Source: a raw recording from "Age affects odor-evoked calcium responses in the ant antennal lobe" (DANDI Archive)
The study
The authors image odour-evoked calcium signals in the antennal lobe of living clonal raider ants (Ooceraea biroi), comparing young, nurse-like workers (about two weeks old) with older, forager-like workers (about two months old). Ants receive general odorants or alarm pheromones at 3% or 48%, or the paraffin oil solvent.

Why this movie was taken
It is one recording of many in that collection: a 15-day-old worker given 3% propionic acid, a general odorant. GCaMP6s labels Orco-positive olfactory sensory axons in the glomeruli (brighter when calcium rises). Two-photon imaging of the right antennal lobe; up is lateral, right is anterior, though the picture may be rotated or mirrored. Top row: mean of 4 planes 25-70 µm deep; bottom row: mean of 4 planes 85-130 µm deep; glomeruli outside these planes are missed. Left: fluorescence; right: change from the mean of the first 3 volumes (dark grey none, brighter a rise, black a fall). 40 volumes, 1.21 s apart, 0 to 47.18 s; 0.385 µm per pixel. Odour triggered from 2.4 to 7.4 s (the archive states a 3 s lag). Planes were aligned in x and y only; depth motion can cause flicker or mottling, and bleaching slow dimming; neither was corrected.

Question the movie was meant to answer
Does calcium in the glomeruli change around the odour, and if so where, when and for how long?

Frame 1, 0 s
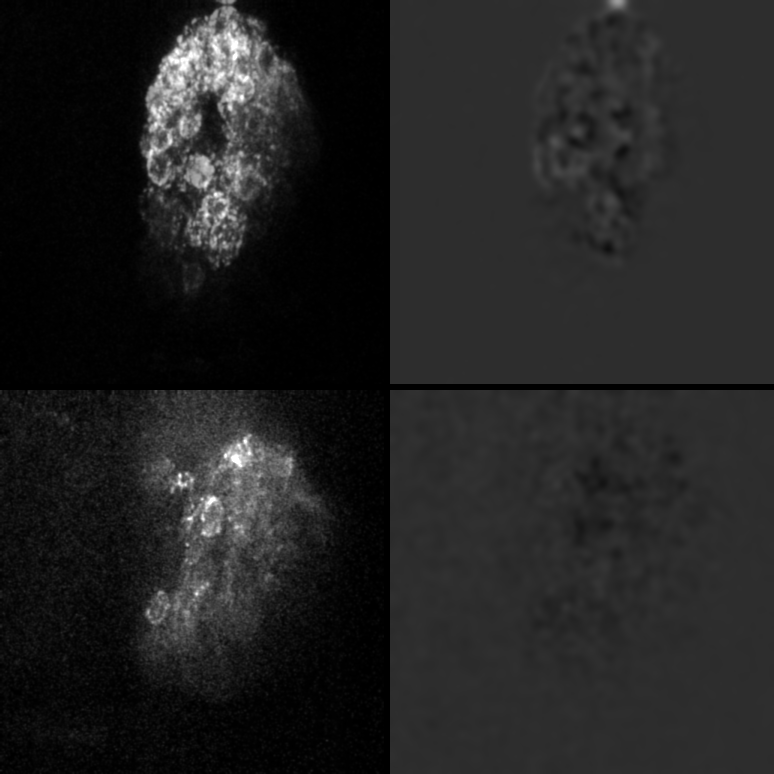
The antennal lobe is the ant's first olfactory relay: sensory neurons in the antenna send axons here and end in glomeruli, where they synapse onto local interneurons and projection neurons. In insects generally, neurons expressing the same receptor tend to converge on one glomerulus, so an odour is represented by which glomeruli are activated. Clonal raider ants have roughly 500 of them. Odorant gates receptor-Orco channels in the antenna, spikes travel down the axons, and calcium enters the terminals, where GCaMP6s reports it. The signal is therefore sensory input, not lobe output. The experiment asks which glomeruli 3% propionic acid recruits, and for how long.

For now the lobe is at rest, before the odour trigger. GCaMP6s-filled terminals pack the shallow planes into a dense mosaic; several glomeruli appear as rings, probably because the axons end mainly in their outer rims. The dark gap within the mosaic lacks labelled axons. Deeper, only a few glomeruli stand out from streaky, diffuse signal, which may include axon bundles and scattered light. Resting brightness reflects axon density and GCaMP6s level as well as calcium. The fine mottling in the change map, and the bright spot at the lateral edge, fit slight tissue movement better than activation of whole glomeruli.

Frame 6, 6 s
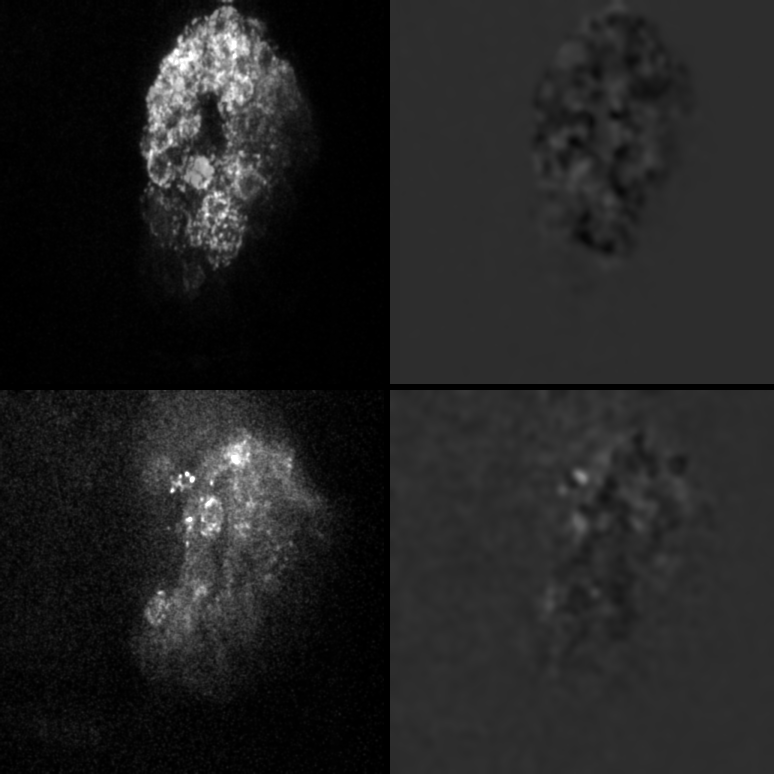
The sensory terminals show no clear odour response yet. The trigger came at 2.4 s, but with the archive's 3 s lag, odour would reach the antenna only around 5.4 s, so this volume may be the first to catch any input.

In the deep planes, a row of beads beside the ring-shaped glomerulus steps up by about a fifth between 5 and 6 s, while the small beaded glomerulus at the edge of the lobe gains only a few per cent and had already done so at 2-4 s. Calcium entry into the bead row is possible: the same beads brighten at about 6 s in a second propionic acid trial of this ant. But the deep bead patterns have also changed and dark patches lie beside the bright ones, so a small depth shift could do it too.

The shallow glomeruli mostly show mottling, with a dark crescent at the medial end since 4 s, which suggests displacement. Their mean signal, level for the first 4 s, is now about 4% lower, too little to interpret. A real response should brighten a whole glomerulus and last over several volumes.

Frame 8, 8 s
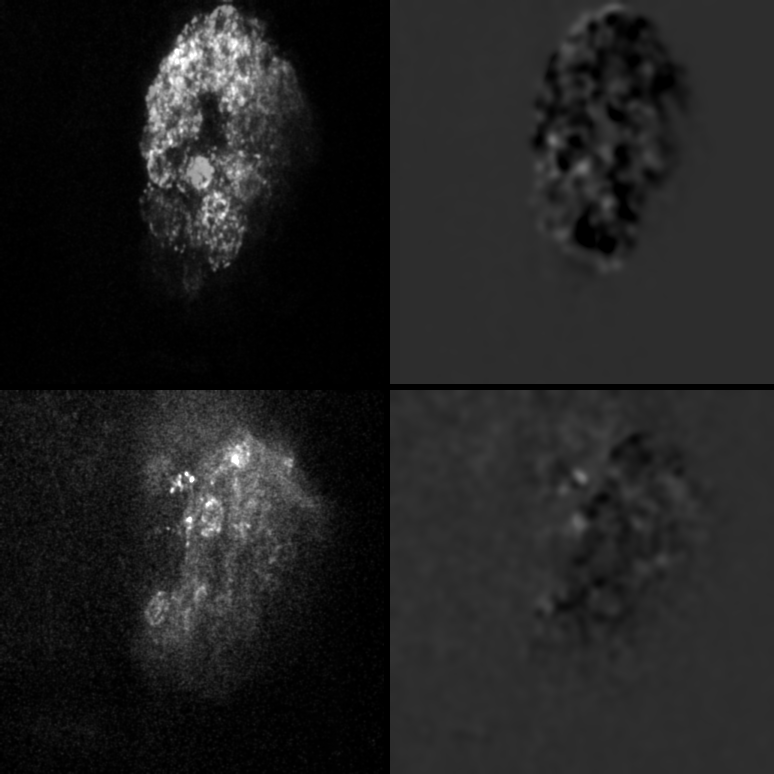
The sensory terminals begin to change soon after odour should have reached the antenna at about 5.4 s, but movement is mixed in. Signal averaged over the shallow lobe has dropped to about 10% below baseline, and the deep planes by less. Fewer spikes arriving from the antenna, or presynaptic inhibition, could lower terminal calcium this broadly. One lateral-posterior patch runs against the trend, at about 7-9% above baseline in both volumes; it could be the start of calcium entry in one glomerulus.

The lobe has also moved. Between 6 and 7 s the mottling deepens abruptly. The strongest fall covers only part of the beaded medial glomerulus and has a thin bright rim just beyond it, as tissue shifting in depth or deforming would produce, possibly through muscle contraction or haemolymph pumping. So single dark or bright spots here cannot be read as activity.

In the deep planes, the bead row beside the ring-shaped glomerulus stays nearly a fifth above baseline, and the small edge glomerulus only a few per cent.

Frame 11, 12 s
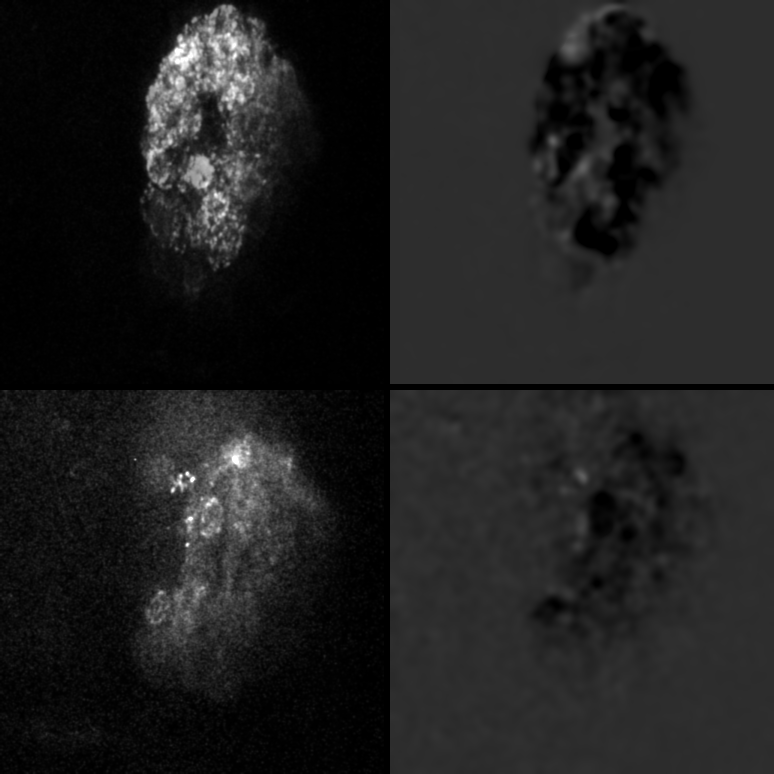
The sensory terminals keep losing signal across most of the lobe while one glomerulus gains it, just as odour should be ending near 10.4 s. The shallow fall, under way since about 5 s, is already slowing and stands near 16%; the deep fall is catching up, reaching about 13%. In the deep planes, dimming grows from part of the ring-shaped glomerulus to nearly all of it, and the medial ring-shaped glomerulus darkens too. Broadly reduced firing or presynaptic inhibition could do this, and in flies propionic acid lowers axon-terminal calcium in some glomeruli (PMC5960692). Photobleaching should start with the first volumes, but the signal was flat for the first 4 s. Tissue displacement still contributes to the pattern, as the changing rims show.

The shallow patch near the lateral-posterior edge climbs from about 13% above baseline at 10 s to 20% at 12 s, having started at 6-7 s. It is about the size of a glomerulus, and its steady climb against the lobe-wide fall fits calcium entering one set of terminals better than a single movement step. The small deep edge glomerulus stays near baseline.

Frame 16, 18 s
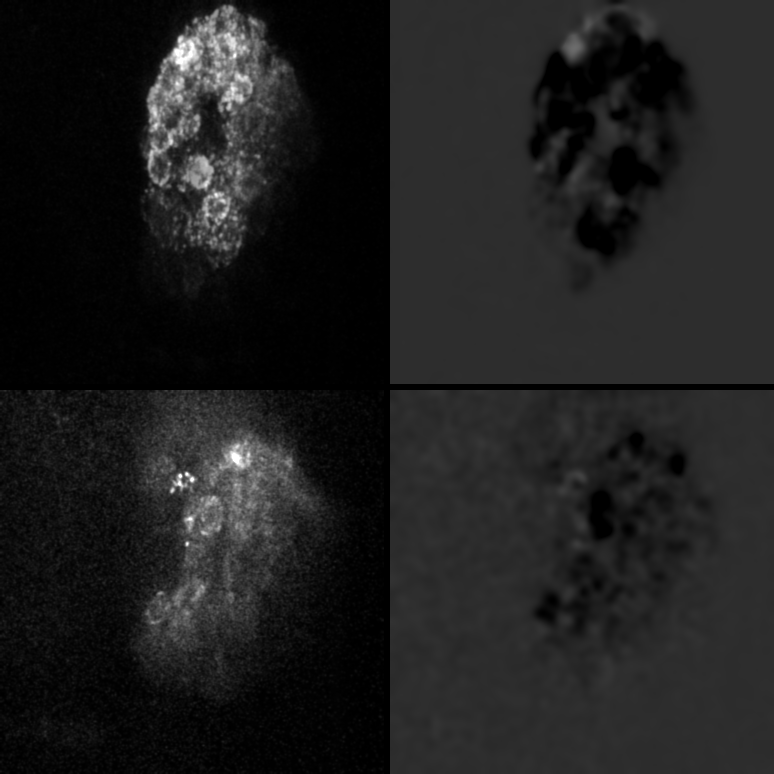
One lateral-posterior glomerulus reaches its strongest signal while the rest of the shallow lobe settles at a lower level, several seconds after odour should have gone. The bright patch has compacted onto a ring-shaped glomerulus and holds about 30% above baseline from 13 to 18 s. Its terminals have probably been taking up calcium since about 6 s. The same glomerulus rises with the same time course in a second propionic acid trial of this ant, but not in its alarm pheromone trial, so a response to the odour is the best reading. Fly sensory axons can also stay active after an odour ends (PMC5960692). A slow local depth shift repeated in both trials is not excluded.

The shallow mean stops falling at about 13 s and stays near 18% below baseline. Ongoing bleaching would have kept lowering it, so a broad fall in terminal calcium remains plausible.

In the deep planes, the ring-shaped glomerulus reaches near-maximal dimming by 13 s, close to 30%, and stays there. Its outline remains but its beads look softer, so part of that loss is probably focus.

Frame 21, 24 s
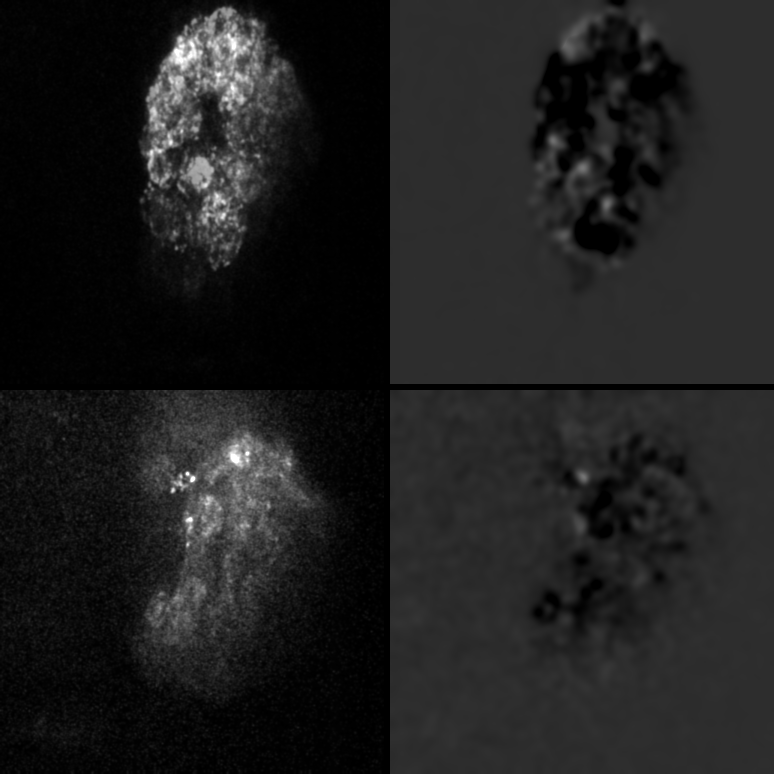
The lateral-posterior glomerulus holds most of its gain, more than 13 s after odour should have ended, although the lobe is shifting again. It stays 20-24% above baseline from 19 to 24 s, down from about 30%, while the surrounding shallow glomeruli stay below baseline. Its outline blurs a little, but the excess barely changes, so it does not depend on sharp focus; a slow loss of calcium from its terminals is the likelier cause of the decline.

Elsewhere movement dominates. Shallow glomeruli that were crisp rings at 18 s now look filled in and blurred together, and small bright patches appear among the dark ones in the posterior-medial part, mostly from 22 s. Losing so many outlines at once fits the lobe moving to another depth better than calcium entering particular axons. The shallow mean hardly changes with this, staying 16-19% below baseline, so depth shifts alone do not set it.

The deep ring-shaped glomerulus stays almost uniformly dark until 22 s, then breaks into dark and near-baseline parts; the medial one becomes a dark ring around a core near baseline. Signal redistributing within a glomerulus suggests refocusing. One bead of the small edge glomerulus brightens at 23-24 s beside a dark spot, probably displacement too.

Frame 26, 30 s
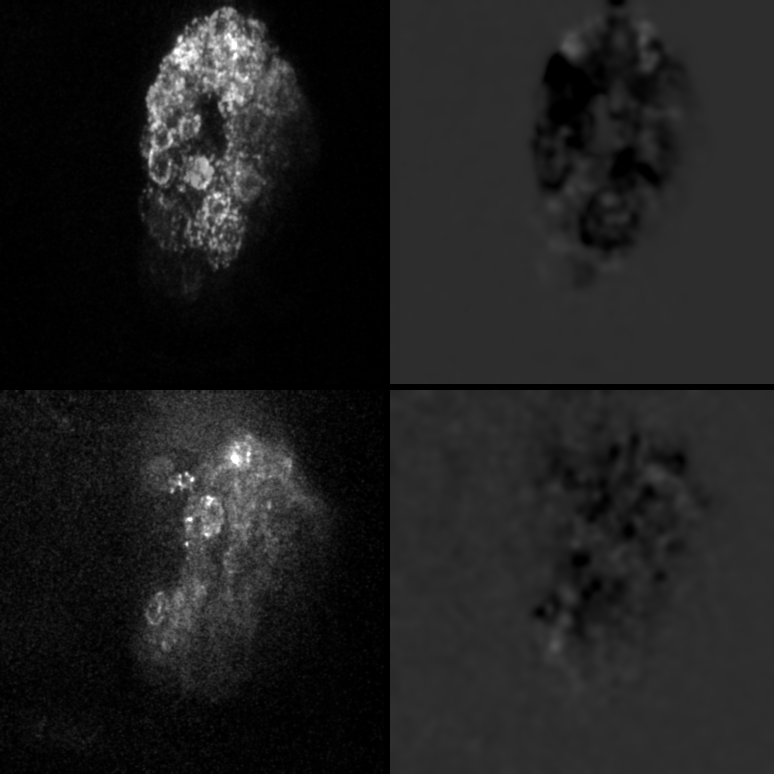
The lobe is rocking back and forth in depth while the lateral-posterior glomerulus keeps a slowly declining excess, about 20 s after odour should have ended. Shallow glomeruli regain crisp ring outlines at 27 s, blur and darken again by 29 s, then sharpen at 30 s. The medial glomerulus follows: nearly all dark at 24-25 s and again at 29 s, but a dark rim around a near-baseline core at 27 and 30 s. Dimming that reverses within one or two volumes, in step with focus, points to movement, probably from muscle contraction or haemolymph pumping.

The lateral-posterior glomerulus stays 17-22% above baseline through these swings, which supports lingering terminal calcium over refocusing. At 30 s, when the rings are as sharp as they have been since the odour, the shallow mean is still about 15% low. So the broad fall is not just defocus either.

In the deep planes, the ring-shaped glomerulus regains more than half of its loss by 28-29 s, with its ring distinct, so much of its earlier dimming was focus; bleaching cannot explain the recovery. The small edge glomerulus's bead excess comes and goes. A faint spot just medial to the medial deep glomerulus persists from 27 s; a late calcium rise is possible, but newly focused terminals are likelier.

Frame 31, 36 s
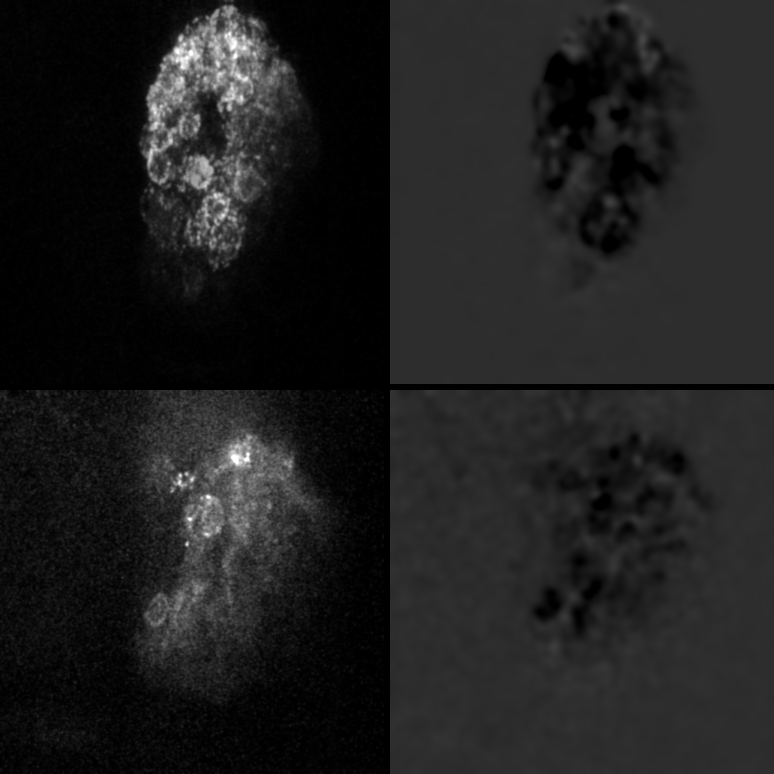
The lateral-posterior glomerulus is losing its excess, falling from about 20% above baseline at 30 s to about 8% by 36 s. That gradual decline fits calcium clearing slowly from its terminals some 25 s after odour should have ended; its second propionic acid trial declines at a similar rate. No other group of glomeruli switches on.

The shallow lobe stays about 15-17% below its starting signal. Its mottling deepens again between 30 and 31 s, although the mean falls by only about 1%, so this is mainly another depth shift. The medial glomerulus darkens beyond its rim while part of its core stays near or slightly above baseline.

In the deep planes, the small edge glomerulus, weakly above baseline early on, now sits roughly 15-20% below it. Part of the ring-shaped glomerulus darkens again from 33 s, while the medial one is only patchily dark at 33-35 s and then nearly solid dark at 36 s. Changes this brief and out of step between glomeruli suggest tissue tilting or deforming, although spontaneous changes in axon firing cannot be excluded. The faint spot medial to that glomerulus has almost gone by 36 s.

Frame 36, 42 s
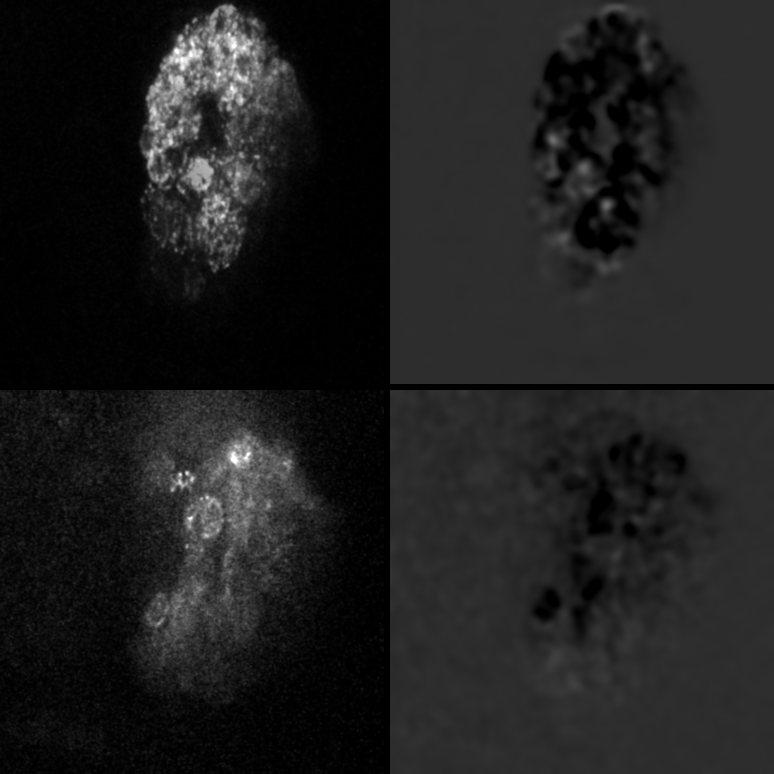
The lateral-posterior glomerulus returns to its starting level at about 40 s, ending an excess that began as odour was expected to arrive. The second propionic acid trial of this ant also returns there at about 40 s, which supports a slow, odour-linked calcium rise and decay in these terminals.

The rest of the lobe makes another step of movement. Shallow dimming merges across the lateral half by 38-40 s as ring outlines blur, and thin bright rims return just beyond the dark medial glomerulus and at the lateral edge. This repeats the pairing at 8 s, so the tissue has probably shifted or deformed again. The shallow mean barely moves, remaining about 15-18% low.

The densely filled glomerulus just medial to the axon-free gap sits up to 10% above baseline from about 38 s. It had the same excess at 7-11 s and 24 s, when neighbouring rings were also blurred, so refocusing is likelier than new firing.

In the deep planes, dimming consolidates over part of the ring-shaped glomerulus, while the medial one opens into a dark rim and refills by 42 s. A bead of the small edge glomerulus brightens at 40 s and is gone by 42 s, too brief for a response. The faint, diffuse rise medial to these glomeruli has no glomerular outline and probably reflects displaced, out-of-focus axons.

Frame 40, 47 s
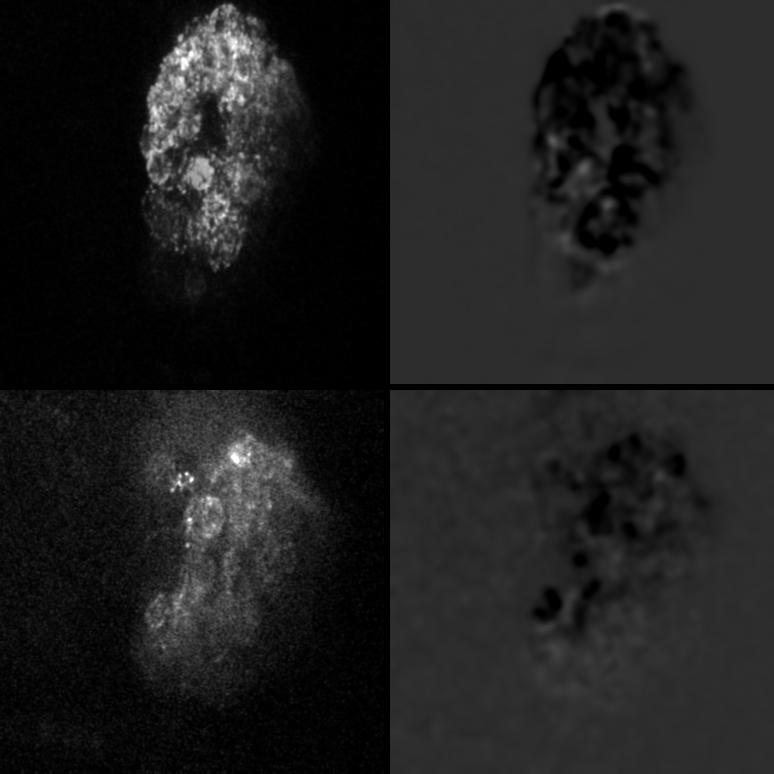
The lobe ends the recording still well below its starting signal, with no glomerulus active, about 37 s after odour should have ended. The lateral-posterior glomerulus, near baseline at 44-45 s, drops about 13% below it by 47 s, joining the widespread shallow dimming. The shallow mean is about 19% low, little different from 13 s. Bleaching may add to this late level, but it does not explain a fall confined mostly to 5-13 s; either inhibition of the axons far outlasted the 5 s odour pulse or a lasting shift of the tissue contributes.

In the deep planes, the medial glomerulus goes from nearly solid dark to patchy at 44 s, darkens at 45 s, lightens at 46 s and darkens again, while the ring-shaped one stays partly dark throughout. A bead of the small edge glomerulus brightens at 44-45 s beside a dark spot, then fades, again suggesting displacement. The densely filled shallow glomerulus keeps its weak excess, which has come and gone with focus.

So these planes show one probable response to 3% propionic acid, a slow rise in a single lateral-posterior glomerulus, and a broad fall that may be odour-driven. Glomeruli outside these planes, and weak responses hidden by movement, could add others.

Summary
In the clonal raider ant, olfactory sensory axons carry odour signals from the antenna to glomeruli, where they contact local interneurons and projection neurons. GCaMP6s reports calcium in these axons, so the movie follows input to the lobe rather than its output.

At 0 s, terminals form a dense shallow mosaic, while deeper planes show a few ring-shaped or beaded glomeruli. With the 3 s lag, odour should arrive near 5.4 s and end near 10.4 s. Two changes start about then. Shallow signal falls by about 17% between 5 and 13 s and then stays low, with a smaller, slightly later fall in the deep planes. Against this, one glomerulus-sized patch at the lateral-posterior edge rises from 6-7 s, holds about 30% above baseline at 13-18 s, and fades to baseline by about 40 s. Movement overlies both: a step at 6-7 s, then ring outlines that blur at 24 s, are crisp at 27, 30 and 36 s, and blur again by 38-40 s, probably from muscle contraction or haemolymph pumping.

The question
Yes, probably, in one place. A single shallow lateral-posterior glomerulus brightens from about the expected odour arrival, peaks after odour should have ended, and decays over some 20 s. It rises through movement steps and changes little when the rest of the lobe goes in and out of focus. The same glomerulus follows the same course in a second propionic acid trial of this ant, but not in its alarm pheromone trial. A slow local displacement repeated in both trials is not excluded.

Calcium may also fall broadly. The dimming starts near odour arrival and flattens by 13 s, unlike steady bleaching, and remains at 30 s when rings are crisp. All four propionic acid recordings compared, from three ants, lose 15-20% or more by about 13 s, and one largely recovers. Smaller falls after other odours, and no solvent trial here, keep this open. Other bright or dark spots are mostly movement, and unsampled glomeruli may respond.

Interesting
1. The lateral-posterior rise is slow and outlasts the odour by about 30 s. Lingering odour, slow receptor shut-off or prolonged axon calcium could explain it; prolonged sensory-axon responses occur in flies (PMC5960692). I am fairly confident of the rise, not its mechanism. Repeated odour and solvent trials with a calcium-insensitive second fluorophore would test it.

2. A broad fall could be odour-driven inhibition: in flies propionic acid lowers sensory-axon calcium in some glomeruli (PMC5960692), and GABA receptors sit on sensory terminals (PMC4994068). Nothing here reports inhibition directly, and its persistence to 47 s is unusually long. Confidence is moderate to low. Blocking GABA receptors would separate central from antennal causes.

3. The densely filled glomerulus has a weak excess at 8, 24 and 47 s, when neighbouring rings blur, but not at 36 s, when they are crisp, so refocusing is likely.

4. The first clear movement step, at 6-7 s, follows expected odour arrival, and the repeat trial has one at about 6 s. The ant may move in response to odour or airflow, but later steps allow coincidence. Antennal and body video would test it.

